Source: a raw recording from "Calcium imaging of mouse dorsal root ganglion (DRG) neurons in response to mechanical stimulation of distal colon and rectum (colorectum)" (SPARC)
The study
The authors removed mouse colorectum with its spinal nerves and T12 to S1 dorsal root ganglia (DRGs) still connected, in 32–34°C Krebs solution. They stimulated the colorectum by distension, mucosal shear flow and chemicals (acidic hypertonic solution, inflammatory soup) to characterise the sensitivity of its sensory neurons and locate them among the DRGs.

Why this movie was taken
It is one of many recordings made to survey which DRG neurons respond to each stimulus. It shows the S1 DRG of mouse 20200910 (saline group; sex and age not given). By its file name, the stimulus is graded colorectal distension, steps from 15 to 60 mmHg; onset times are not recorded. VGLUT2 sensory neurons express GCaMP6f, brighter when calcium rises; only a small share of a ganglion's neurons serve the colon. Left: widefield fluorescence, reduced in size. Right: same field, aligned, showing each spot's rise over baseline relative to its surroundings (black none, white 7%), lightly smoothed; it hides whole-field changes, and movement, focus shifts or debris can light it up. Rings or crescents when tissue shifts are probably dust. The 157 frames are one in 7 of 1096, so brief events can be missed. No time stamps (complete recordings in this series last about 30–35 s); scale unknown. "Lyr1" is not explained.

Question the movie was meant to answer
Do any neurons in this ganglion change calcium during colorectal distension, and if so, where and when?

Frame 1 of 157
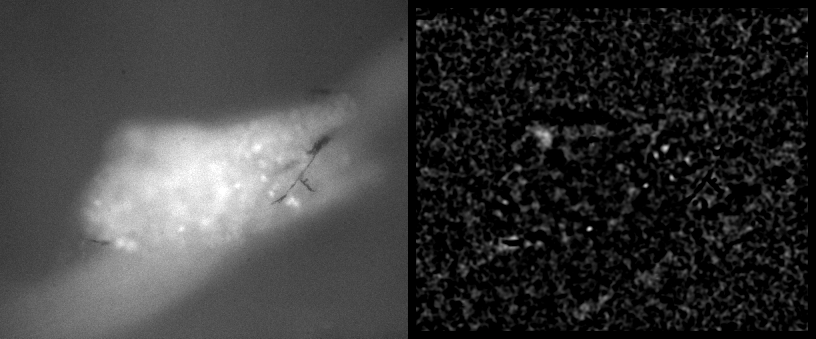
This is an S1 dorsal root ganglion, a cluster of sensory neuron cell bodies set along a nerve that tapers away at both ends. Each neuron sends one axon branch to the periphery and another toward the spinal cord. In mice, S1 neurons that serve the colorectum generally reach it through the pelvic nerve. Stretch of the gut wall opens mechanically gated channels in their endings, and spikes travel toward the cord. When a spike invades the cell body, voltage-gated calcium channels open and GCaMP6f brightens, so the soma reports firing that began in the gut. Graded distension will test which neurons respond, and at higher pressures perhaps those tuned to noxious stretch.

The VGLUT2 neurons glow as a crowded mass, with a few small, bright somata standing out, mainly toward one end and along the lower margin. Standing brightness may reflect high resting calcium, strong sensor expression or shallow position, so it does not itself show firing. Several soma-sized spots already sit above baseline, including one near the lower margin and a loose group toward the tapering end. These could be neurons with ongoing activity or calcium falling from an earlier rise, but bleaching or a small shift of bright cells could look the same. A single frame cannot tie them to distension.

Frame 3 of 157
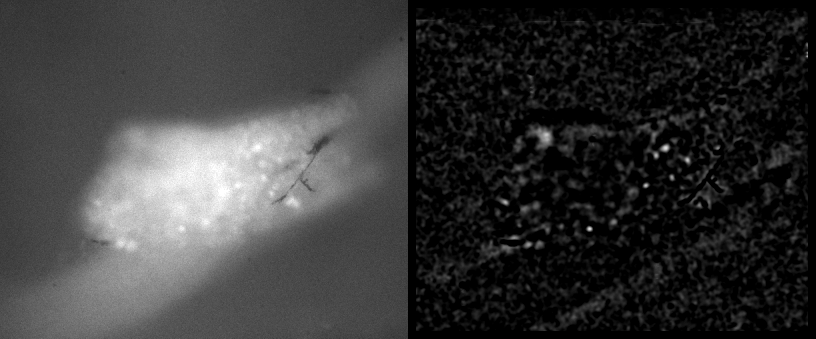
No neuron in the ganglion visibly starts or stops a calcium rise over this interval, probably about 0.4 s if the recording lasts as long as others in its series. The same soma-sized spots near the lower margin and toward the tapering end stay above baseline at nearly the same strength, and no new cell joins them. Somatic GCaMP6f signals in DRG neurons typically take from several hundred milliseconds to seconds to fall, so this is too short to rule out a slow decay, but it gives no sign of a fresh burst of firing.

The broader patch by the upper margin also holds steady. It is larger than the small bright somata and borders a dark strip along the ganglion's edge, while faint bands now follow the nerve. That pattern suggests a slight tissue or focus shift relative to baseline, which could also produce some of the soma-sized spots. Nothing here can yet be called a distension response.

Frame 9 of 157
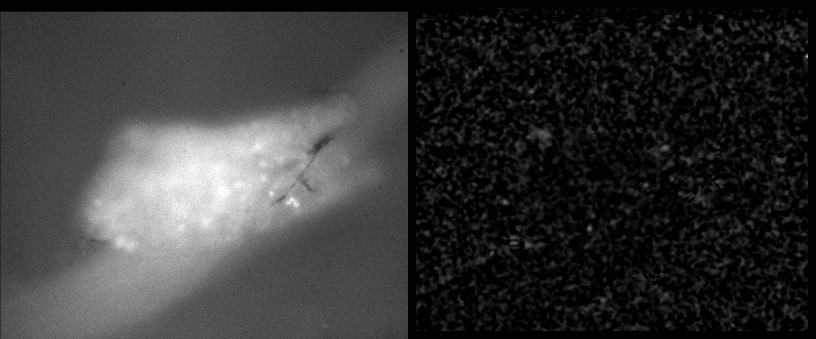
The ganglion as a whole starts to move, and its apparent calcium rises shrink together, which points to mechanics rather than firing. It lies still for most of the interval, then shifts over the last few frames, probably within about 0.6 s, by some 3 to 4% of the image height. As it does, the soma-sized spots at the lower margin and toward the tapering end fall to roughly half their strength. The broad patch at the upper margin weakens with them, as do the dark strip beside it and the outlines of the debris. Unrelated neurons would not normally lose calcium in step with debris and a tissue edge. The small bright soma on the lower margin blurs while the cluster beside the branching debris sharpens, as if the ganglion also tilted or changed depth.

The earlier suggestion of ongoing activity or decaying calcium in these cells now looks unlikely, since the spots mostly reflected an offset from the baseline position. Distension may be tugging the ganglion through its attached nerve, but with no recorded onset that is a guess. No neuron shows a fresh calcium rise.

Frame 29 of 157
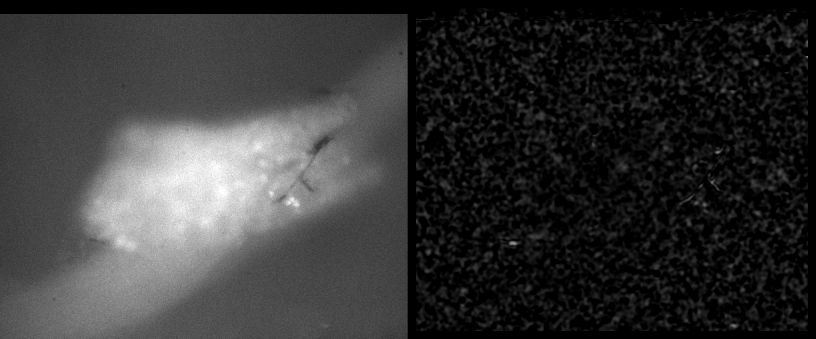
The ganglion is held away from its starting position for the whole interval, probably about 4 s, and the sensory neurons stay quiet. The offset barely changes, creeping only slightly outward, so this is a sustained pull rather than a twitch. That would suit a pressure step, since in a closely similar preparation each step lasted 5 s (PMC6513768), but one hold without a pressure trace cannot prove it.

The soma-sized spots and the upper-margin patch sink further in the first second or so and then linger as weak remnants at about a quarter of their starting strength. A slow calcium decay would keep falling, so a steady focus offset fits better. Meanwhile a thin streak where a dark fibre meets the bright somata on the lower margin, the outlines of the branching debris and faint patches in the mid-ganglion and at the tapering end build over the first second or two and then waver. They gain strength together while the tissue is displaced, so they look like displacement too. If the colon is being distended now, no neuron visible here shows a distinct rise.

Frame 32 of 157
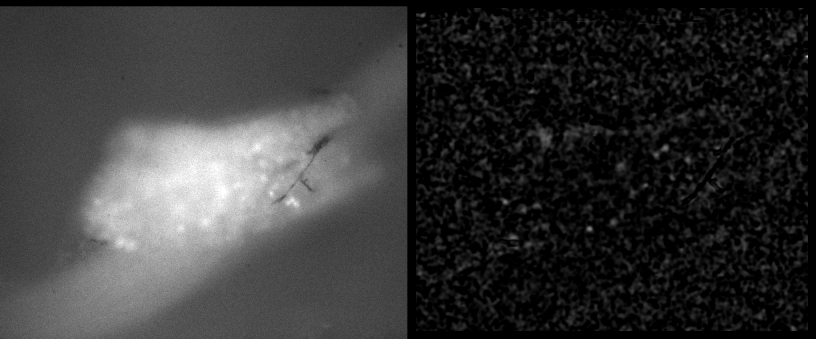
The ganglion springs back toward its starting position, and the apparent calcium rises return with it, so the mechanical reading gains support. The main movement takes only about 0.2 s at the end of the interval and undoes more than half of the displacement. Several soma-sized spots at the lower margin and toward the tapering end strengthen as it happens. The diffuse upper-margin patch and a band along the ganglion's edge reappear too, much as at the start. Meanwhile the debris changes from bright outlines to a dark trace, and the streak on the lower margin breaks into weak bands. Somata on that margin sharpen as the cluster beside the debris softens, reversing the earlier tilt or depth change.

Neurons firing together could also light up several somata, but would not alter an edge and debris. After a hold of nearly 5 s, such a sudden return looks like the release of a sustained pull, perhaps the end of a pressure step, though that is a guess. One faint mid-ganglion spot was already present before the shift and strengthens only slightly, so it is not a convincing response.

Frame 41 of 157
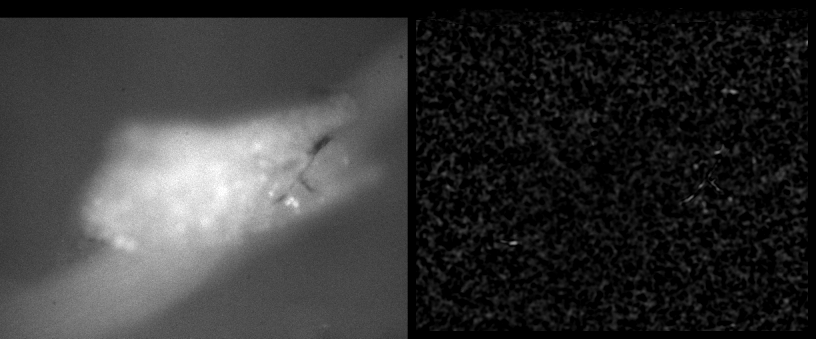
The ganglion relaxes near its starting position for roughly 1.5 s, then is pulled away again, and no neuron shows a calcium rise of its own. During the rest it creeps back slowly, as stretched tissue does, without quite reaching its original place. The soma-sized spots at the lower margin and toward the tapering end strengthen slightly over this creep, then nearly all vanish within probably 0.4 s. The upper-margin patch goes with them. Somatic GCaMP6f transients usually fade gradually and differ between cells, so such a shared, abrupt loss fits movement better.

This second excursion carries the ganglion about a third farther than the first, and the losses are deeper, with the upper-margin patch almost gone. The lower-margin somata blur, the cluster beside the debris sharpens, and debris outlines and the thin streak return. A larger pull of the same kind is what a higher pressure step might produce through the attached nerve. Colon contractions could also pull, and without a pressure trace the drive remains a guess. A weak afferent response could still be hidden beneath the motion.

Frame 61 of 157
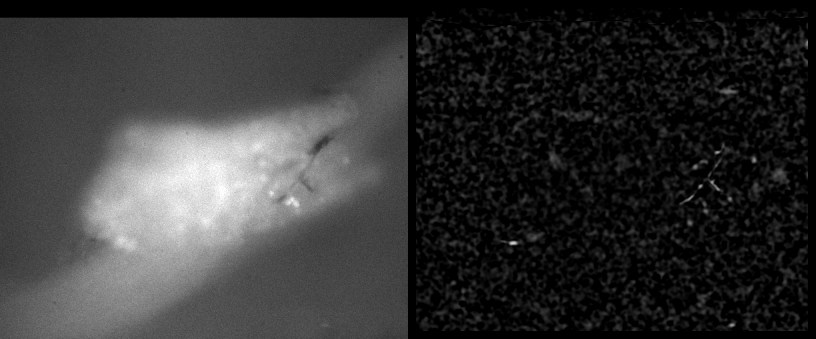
The sensory neurons still show no convincing calcium response while the ganglion is held at its second displacement for probably about 4 s. The offset is nearly constant and about a third larger than in the first hold. The debris outlines strengthen within the first second or so to a nearly complete branch and then waver, and weak spots gather around it. One spot matches a small bright soma near the tapering end, while a vaguer patch lies farther along that margin. All are stronger than during the first hold in roughly the proportion that the displacement is larger, and the debris scales with them. Displacement therefore explains them better than firing, though a weak response in that soma cannot be excluded.

A faint mid-ganglion patch appears and wavers for the whole hold, and the upper-margin band does the same. Neither shows the rise and gradual decay expected of a somatic transient. A faint patch beside the lower-margin streak emerges in the second half, but it adjoins that motion-sensitive edge. If distension is under way, it is not recruiting a clear group of S1 afferents here.

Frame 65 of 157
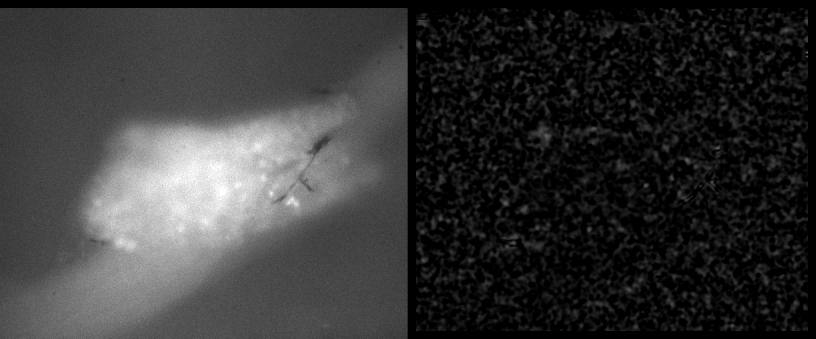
The ganglion is released from its second excursion, and the weak signals around the debris disappear with the movement, so they were probably not afferent firing. Little changes at first. Then, in a single step of about 0.2 s, more than half of the displacement is undone. The debris outlines, the lower-margin streak and the neighbouring spots fade together as many somata look crisper. The spot on the small soma near the tapering end goes too. I had left a weak response there open, but its loss in step with debris now makes that unlikely.

The soma-sized spots that marked the earlier rest positions are only beginning to return, so the ganglion may be passing through a depth close to its baseline. A diffuse patch reappears at the upper margin in the last frame, where the patch of the earlier rests lay. The hold again lasted nearly 5 s, like the first, which favours a timed stimulus over irregular contractions of the colon. No distension response is evident.

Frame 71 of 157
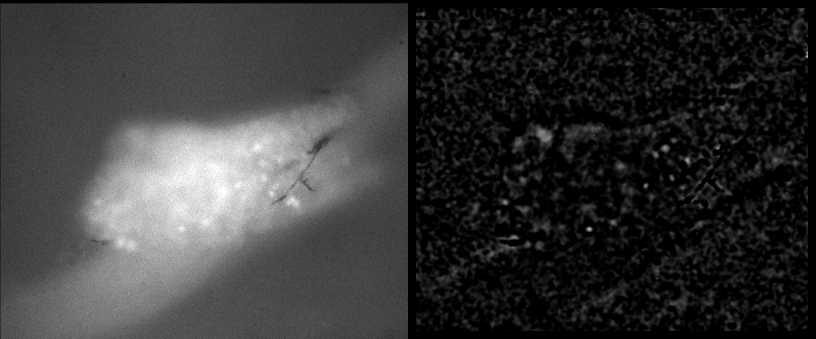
The ganglion relaxes back near the position it held at the start and after the first excursion, bringing the same apparent calcium rises with it. Its return is quick at first and then slows to a creep, as expected of stretched viscoelastic tissue. The soma-sized spots toward the tapering end and the one near the lower margin reappear within probably 0.2 s and strengthen over the next second as the creep continues. The upper-margin patch and adjoining band build alongside them, dark strips form along the ganglion and nerve edges, and the debris becomes a dark trace.

The spots belong to the rests, not to the excursions. If the excursions are pressure steps pulling on the nerve, these cells look brighter when the colon is slack, the opposite of what distension-driven firing should give. A discharge triggered by release could in principle do this, but the shared onset with edges and debris favours displacement of bright somata. No neuron rises independently of the movement.

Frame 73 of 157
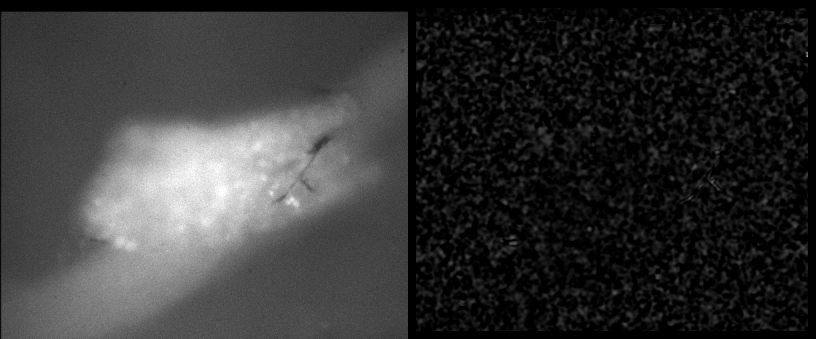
The ganglion is pulled away from its near-starting position for the third time, and the apparent calcium rises collapse with it. The soma-sized spots toward the tapering end and near the lower margin hold, with some weakening, then mostly sink toward the background in a single step, probably about 0.2 s. The upper-margin patch, the edge bands and the dark debris trace go too, leaving only faint remnants. The lower-margin somata soften in that step.

This weakens the idea of a sustained discharge holding calcium on a plateau. When firing stops, calcium clearance and GCaMP6f unbinding should leave decaying tails that differ between somata, not one shared drop. The three departures come at nearly equal intervals, probably about 6.5 s, with holds of nearly 5 s. That clockwork timing fits computer-timed distension steps better than colon contractions, although no pressure trace confirms it. No afferent response to distension is evident.

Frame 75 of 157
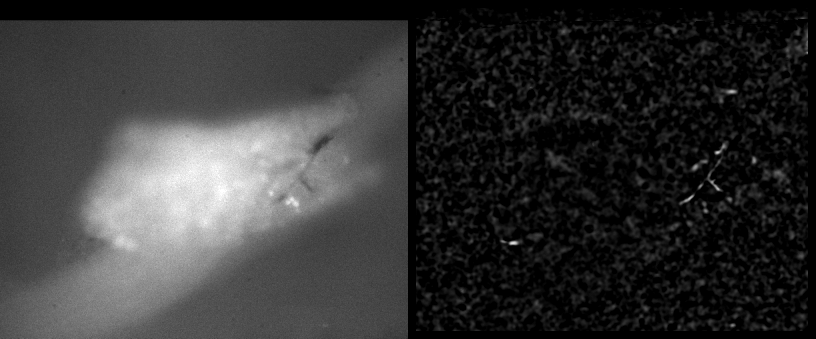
The ganglion finishes its third outward swing, and the signals that accompany displacement return without any sign of independent firing. The swing carries it farther than before, about half as far again as the first excursion and roughly a fifth beyond the second. Within a single step, probably about 0.2 s, the branching debris lights up almost completely, the streak at the lower margin brightens, and a similar short streak appears beside the dark notch on the upper edge near the tapering end. All then hold nearly level. The lower-margin somata blur further, so the previous note caught the ganglion only partway.

The weak spots around the debris also come back, including the one on the small soma near the tapering end and the vaguer patch beyond it. That soma has now appeared and disappeared with the ganglion's position, and its signal grows with the size of the excursion just as the debris does. Refocusing or tilt therefore explains it better than a colon afferent coding pressure. Three successively larger pulls resemble rising pressure steps, but nothing here rises apart from the debris.

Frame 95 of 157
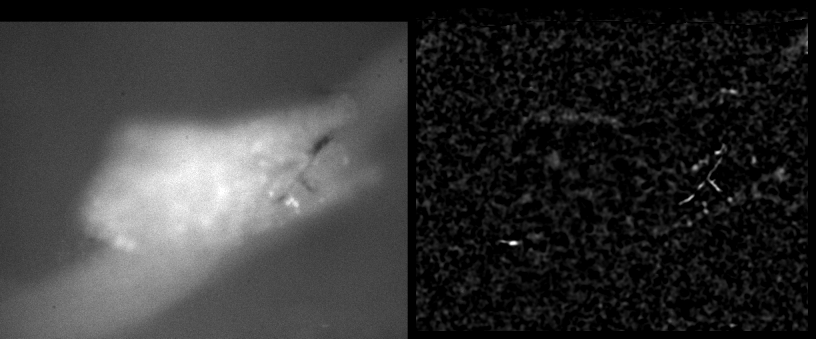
The sensory neurons remain without a convincing calcium response while the ganglion is held at its third and so far largest displacement for probably about 4 s, with almost no further drift. The debris branch, the lower-margin streak and the short upper-edge streak stay bright throughout. The spots around the debris persist, with a few more faintly visible along the tapering end's lower margin, but none shows a distinct onset and decay.

The one candidate worth following is the faint mid-ganglion patch. It starts diffuse, looks more compact about midway, and is still there at the end, wavering by little more than the background flicker. A deep, blurred afferent firing weakly could look like this. However, a similar patch accompanied both smaller excursions and is stronger in this larger one, as the debris is, so a focus offset is likelier. If the colon is at a higher pressure now, it is not recruiting any clearly visible S1 neurons.

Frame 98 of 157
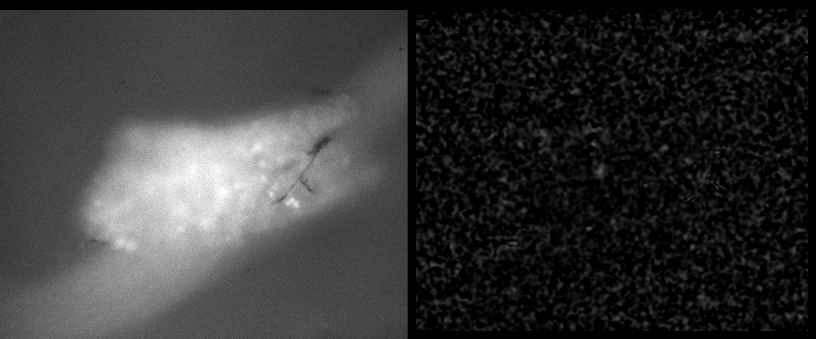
The ganglion is released from its third excursion, and the faint mid-ganglion patch I was following fades with the movement, so it was probably a focus effect rather than a weakly firing afferent. Over probably 0.4 s the debris branch, the lower-margin streak and the upper-edge band fade almost to nothing as many somata sharpen. The hold has again lasted nearly 5 s, matching the others.

A different soma-sized spot emerges as these signals fade. It lies mid-ganglion, nearer the tapering end than the lost patch, is barely visible at first and then strengthens over about 0.2 s. The ganglion has crossed this same offset five times before, outward and back, and no spot of this strength appeared there. Simple refocusing on the way past is therefore a poor explanation, and a neuron whose calcium has just risen becomes a real possibility. It comes as the pull is released rather than as it begins, so it would not be a plain response to stretch. Its behaviour over the next rest will help to judge it.

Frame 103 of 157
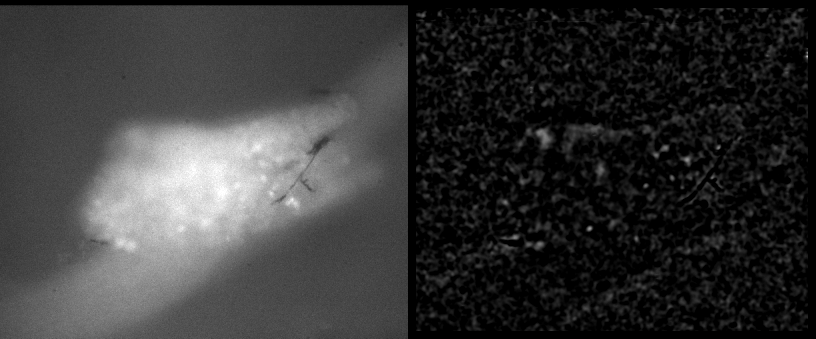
The ganglion settles near its starting position, and the familiar apparent calcium rises build with it. The upper-margin patch and the lower-margin spot appear within probably 0.2 s. The spots toward the tapering end are clear about 0.2 s later, and all then strengthen modestly as the tissue creeps back. The debris turns into a dark trace, and faint bands form along the nerve. Near the dark fibre on the lower margin, spots also emerge over the bright somata, but the fibre's own streak changes alongside them, so displacement explains them better than firing.

The mid-ganglion spot behaves differently. It persists for about 1 s at nearly the same strength and is about 2% brighter against its surroundings than in the previous rest, although the ganglion now sits within a pixel or two of the same offset. The other spots return to about the same strength as then or slightly weaker. A broad, rather blurred soma with raised calcium fits this, making it the best candidate so far. A small tilt or change of depth at the same offset could still bring it into focus, and sustained brightness without a decay is not proof of firing.

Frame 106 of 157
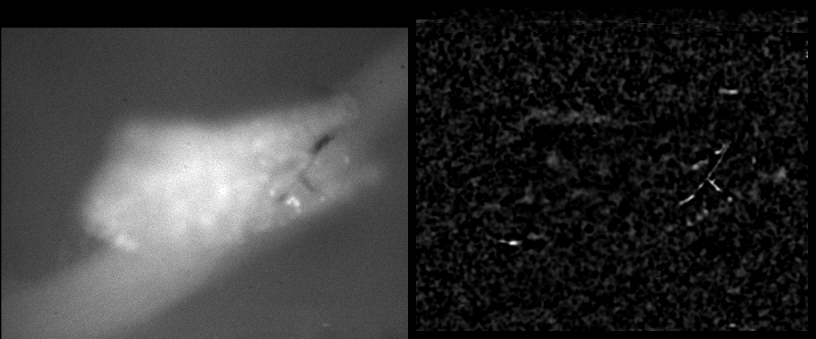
The ganglion is pulled away for the fourth time, and most neurons again brighten and dim with its position. The soma-sized spots hold, halve as the movement begins and are nearly all gone within probably 0.4 s, while the debris branch, both streaks and nearby spots light up as the lower-margin somata blur. This excursion is the largest, about twice the first. Four growing pulls at intervals of about 6.5 s match in number and order the four rising pressures, 15, 30, 45 and 60 mmHg, used on the colorectum in a closely similar preparation (PMC6513768). The pull probably reaches the ganglion through its nerve, though nothing here measures it.

The flagged mid-ganglion spot outlasts the others by about one sample and then fades, and a faint patch returns close to where the earlier one was lost. Calcium clearing more slowly than the movement could give that lag, but the defocus of this large shift removes fine contrast anyway, so its disappearance says little. It shows no rise with the onset of this pull, and no clear distension response is evident.

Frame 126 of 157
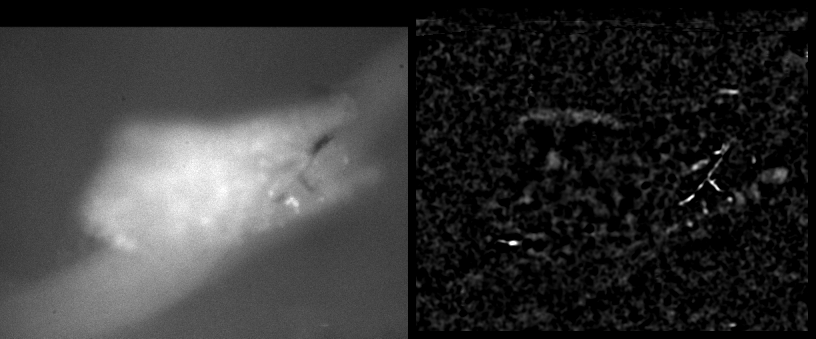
The ganglion is held at its largest displacement for probably about 4 s, and no sensory neuron shows a separate calcium transient. Within the first second the debris branch and the spots near the tapering end reach their full strength, and they then hold nearly steady while the offset stays almost constant. Every signal that belongs to the displaced state is stronger than in the earlier holds. The debris, the streaks, the small soma, the mid-ganglion patch and the upper-margin band have all climbed in steps with the size of the pull.

A neuron coding pressure would also climb step by step, so grading alone does not exclude firing. Debris cannot fire, however, and it climbs in the same proportions, which makes graded movement the simpler account of them all. The vaguer patch at the tapering end's lower margin grows early, wavers and is still strong at the end. Slow calcium build-up in a blurred neuron is possible, but the patch lies along the tissue edge and follows the same staircase. Whether it survives the release of this pull would be a useful test.

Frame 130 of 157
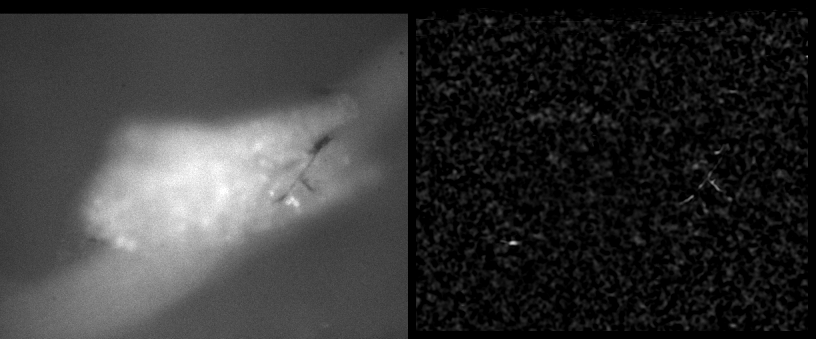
The ganglion begins to be released from its fourth excursion, and the vague patch at the tapering end's lower margin fails the test set last time, so it was probably not a neuron slowly accumulating calcium. It weakens slightly over probably 0.6 s, then halves in a single step of about 0.2 s. Most of the debris branch, the upper-edge streak and the neighbouring spots fade in that step too, as many somata sharpen and about half of the displacement is undone. Calcium clearing from a soma would not be expected to keep time with debris.

The mid-ganglion patch dims a little earlier and is then hard to tell from the background. That slight lead is close to the flicker and could reflect a small early depth change, so it is weak evidence for a decaying transient.

The fourth hold, like the others, lasted nearly 5 s. Equal holds of growing size are what a programmed series of pressure steps would be expected to impose, so the end of the fourth may be the end of the highest pressure. No neuron rose clearly during it.

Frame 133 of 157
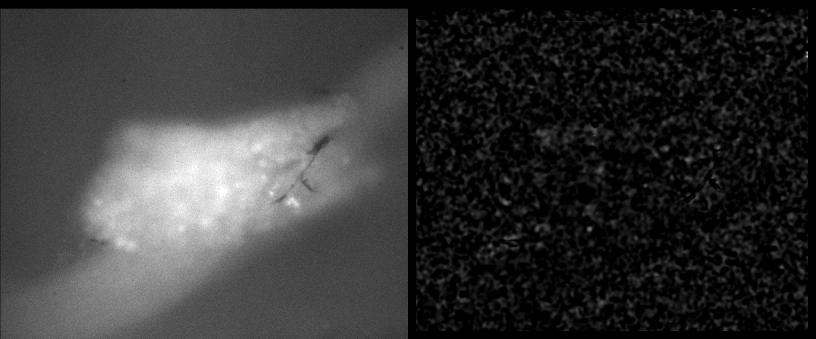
The ganglion continues to relax toward its starting position, and the neurons' apparent calcium rises follow. Over probably 0.6 s, the last debris outlines and the bright lower-margin streak break into weak, partly dark traces. A diffuse mid-ganglion patch appears first, then tightens to soma size about 0.2 s later. By then the small lower-margin spot and those toward the tapering end are also emerging, and the upper-margin patch becomes clearer last. The ganglion has not fully settled, and the return is slower than after the smaller pulls, as might follow the largest stretch.

The mid-ganglion spot is the one flagged at the end of the third pull, and it is back at nearly the strength it had before the fourth. During the first three pulls and their releases the tissue passed through the same offsets without showing it like this. Something about that place has therefore changed since, either raised calcium in a deep soma or a lasting change in tilt or depth. It rises as the pull is released, not when it starts, so it does not look like a simple response to distension.

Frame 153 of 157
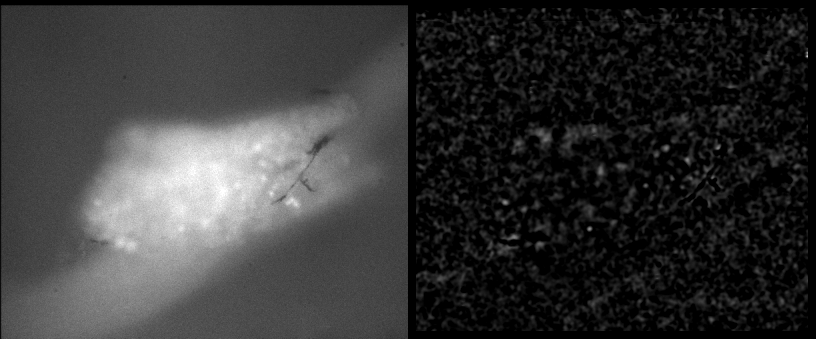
The ganglion settles near its starting position and stays there for probably about 4 s, much longer than its earlier rests, while no neuron shows a convincing calcium transient. The upper-margin patch, the edge band and the spots toward the tapering end strengthen over roughly the first one to two seconds, alongside the dark debris trace, as the tissue creeps back. They then stay nearly level with small wavering, though the spots remain weaker than at the start. A plateau could mean sustained afferent discharge, but these signals still share their onset with debris and tissue edges.

The pull expected about 1 s into this interval has not come. Four growing pulls followed by rest is what a four-step distension series would give, so the series has probably ended.

The mid-ganglion spot stays above its early level and wavers. It is compact about midway, sinks within a second, and is compact again near the end with a second spot faintly beside it. The ganglion's offset is steady meanwhile, so sideways movement does not explain the wavering. It is only slightly larger than the flicker of similar patches, so weak firing is possible but not shown.

